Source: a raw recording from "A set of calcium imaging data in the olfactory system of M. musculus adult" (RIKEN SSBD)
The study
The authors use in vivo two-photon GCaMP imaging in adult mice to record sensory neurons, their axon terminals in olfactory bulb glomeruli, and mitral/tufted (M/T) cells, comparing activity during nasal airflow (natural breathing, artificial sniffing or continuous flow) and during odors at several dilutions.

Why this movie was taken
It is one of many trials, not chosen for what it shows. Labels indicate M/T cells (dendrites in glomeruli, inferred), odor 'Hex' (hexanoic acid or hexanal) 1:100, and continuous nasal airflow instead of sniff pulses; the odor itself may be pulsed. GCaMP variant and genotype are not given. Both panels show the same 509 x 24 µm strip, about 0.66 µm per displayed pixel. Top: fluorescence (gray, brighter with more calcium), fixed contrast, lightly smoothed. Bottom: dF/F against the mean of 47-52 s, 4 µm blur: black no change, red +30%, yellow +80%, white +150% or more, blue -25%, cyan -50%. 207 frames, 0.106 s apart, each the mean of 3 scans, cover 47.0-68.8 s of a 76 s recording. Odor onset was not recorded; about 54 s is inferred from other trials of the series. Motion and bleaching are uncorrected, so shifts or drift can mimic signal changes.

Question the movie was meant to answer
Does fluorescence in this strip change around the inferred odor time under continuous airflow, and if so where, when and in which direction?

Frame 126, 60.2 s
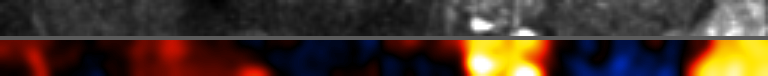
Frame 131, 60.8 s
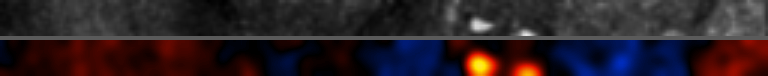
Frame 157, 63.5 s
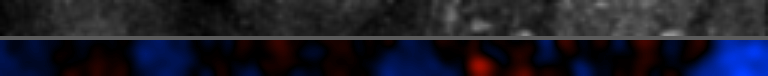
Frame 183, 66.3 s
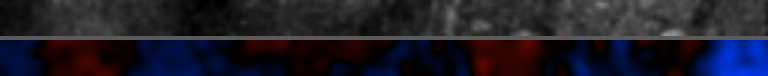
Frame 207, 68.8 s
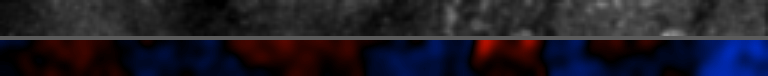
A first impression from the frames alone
Strongly excited far-end glomerulus flips within about 0.4 s to a border-limited undershoot lasting more than 7 s. Seen: calcium falls from about +10% at 60.8 s to about -20% at 61.2 s and -25% near 62 s, and is still about -14% at 68.8 s. The edge matches that of the excited zone, and the neighbouring bright neuropil is near baseline. In the raw signal these tufts become dimmer than neighbours they equalled before the odor. The undershoot does not simply scale with excitation: the dim-half patch peaked at 100-130% but undershoots only weakly. Known: inverted post-odor glomerular responses lasting seconds occur in mice [PMC13066794]. Inference: this glomerulus probably had tonic calcium activity, perhaps airflow-driven, that was removed by inhibition, hyperpolarization or loss of sensory drive.

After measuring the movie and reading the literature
Smell-driven glomerulus dips below rest after odor
In 4 of 4 trials at one imaging strip, the most strongly odor-excited glomerulus fell well below its resting calcium level after the odor and stayed there for about 8 s to the end of the clip, and in the 2 trials with pulsed air it also lost about three quarters of its response to each air puff.

No blank trial, second channel or pharmacology exists here, so what follows establishes a signal and not its cause. The strip crosses several olfactory-bulb glomeruli while hexanoic acid or hexanal is pulsed for about six seconds. When the pulses stop, the far-end glomerulus, the most strongly driven, does not return to rest: it falls to about 26-30% below baseline by 61.4 s and is still about 15% below after 67 s. This happens in 4 of 4 trials of this strip, with fluorescence losses of 38-49% where baseline windows vary by 1-3%. The border matches the excited zone within about 3 um in the two continuous-flow trials; in one periodic trial some rows could not be measured. Landmarks stay still. The observation stands, but the neighbour also falls 6-11%, and the rapid 'flip' may be only indicator decay.

The first reader inferred that tonic, perhaps airflow-driven, activity was removed. Periodic-flow trials allow a partial test. Before odor each air puff raises calcium in this glomerulus; afterwards that response is 76% and 78% smaller (2 of 2 trials) and partly recovers, while the adjacent airflow zone loses 10% or less. Two adjoining odor-excited zones also lose, in 2 of 2 trials. A fourth excited zone kept its response in one trial and halved it in the other; a fifth had too little to test. Of two unexcited zones, one gained in both trials and one clearly in only one. There is no general rule to claim.

One argument failed. I had taken the larger loss of puff response than of mean brightness as evidence against simple dimming. A static background of about half the baseline lets one scale factor fit both, and their recovery. Dimming is still unlikely: the last odor pulse reaches 80-89% of the first in all four trials, so a large dimming would have to begin within about a second and stay inside one glomerulus. Averaging three scans per frame and the display do not produce the effect, which appears in both panels.

Adapted sensory neurons and bulb inhibition or after-hyperpolarisation remain open; imaging sensory terminals would separate them. Tonic drive by steady flow is untested, since flow was never stopped.

The nearest paper I opened, PMC13066794, already reports inverted, seconds-long post-odor patterns in mouse M/T glomeruli, and PMC13116878 reports airflow-dependent basal activity. The dip is a new case of a known kind. The possible addition is the lost puff response, seen in two trials of one strip. The source paper could not be read.

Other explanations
1. Sensory neuron adaptation (about 40%). For: glomerulus-specific loss of airflow input with seconds-long recovery is plausible (inference). Against, weakly: the last odor pulse still gives 80-89% of the first pulse's rise in unclipped pixels, 4/4 trials; but a strong odor can hide loss of a weak airflow input. Not excluded.
2. Bulb inhibition or intrinsic after-hyperpolarisation (about 45%). For: neighbour nearly preserved, 260-370 gains. Against: no manipulation, and enhancement elsewhere could have other causes. Not excluded.
3. Uniform dimming (vessel absorption, acid quenching), about 8%. My earlier argument that puff response falls more than the mean does NOT exclude it: a static background of 0.079 (of 0.159) or 0.087 (of 0.205) makes one scale factor fit, and it then predicts the later recovery (0.43 and 0.41; observed 0.41 and 0.40). The strip's darkest column is 0.022-0.024, but glomerular background could be higher. Against: a roughly 75% dimming confined to the tufts would have to set in within about a second after a last pulse that is still 80-89% of the first.
4. z-shift or motion (about 2%). Against: still landmarks, 4/4 repeat. A z-shift confined to one glomerulus cannot be tested without a second channel.
5. Bleaching (about 1%). Against: partial recovery in the clip; next continuous baseline 0.219 after 0.207. Trial 11's lower baseline (0.159) is unexplained, and returned to 0.21 in trial 12.
6. Display contrast, gamma or baseline choice (about 1%): see a check.

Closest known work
Nearest opened: PMC13066794 (passages). Two-photon GCaMP6f in M/T dendrites of awake mice; ON and OFF glomerular vectors are anticorrelated (median angle 123.8 deg) and OFF patterns last several seconds. Same: a glomerulus excited by odor is suppressed for seconds afterwards. Different: passive odor in awake mice; the passages read do not measure air-puff-locked response within the OFF period. That measurement is what is left as possibly new.
PMC13116878 (passages): glomerulus-specific basal calcium depends on airflow and sensory spiking; makes a tonic resting level plausible. No post-odor dip in passages read.
PMC8059884 (passages): M/T suppression often with glutamate below baseline; adaptation listed as a cause; bears on rival 1.
PMC6597857 (passages): inhalation-locked suppression; clean-air responses rare; not a post-odor loss.
PMC6397952 (passages): history-dependent M/T responses to concentration steps.
PMC3610170 (passages): M/T GCaMP2 and sniffing; no dip in passages read.
PMC4585128 (opened, search words not matched; abstract): habituation of later odor responses attributed to reduced peripheral input.
PMC4463813 (abstract only): mitral after-hyperpolarisation.

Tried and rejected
- Flip speed as evidence for fast inhibition: fits decay to a floor.
- Mean versus puff loss as a test against dimming: withdrawn; a static background about half the baseline fits both, including recovery.
- 'All excited zones lose, all unexcited gain': rejected (counts above).
- Whole-strip ON/OFF inversion: column r is -0.21 to -0.57, but 0.08 to 0.67 without the far zone, and -0.25 to -0.05 if slow cells are also left out.
- Puff-locked loss in continuous trials: 0.0062 to 0.0030 and 0.0031 to 0.0065, within error of each other; no information.
- Dip depth under steady versus pulsed air: n=2 each, differing baselines; no conclusion.
- Motion, bleaching, saturation: do not explain it.
- Processing: each frame averages 3 scans (9.4 Hz), ample for 1.67 Hz; the clip is an excerpt ending before recovery; the dF/F panel uses one baseline but the gray panel agrees; 4 um blur and light smoothing limit the border claim to a few um; display clipping affects odor peaks, not the dip.

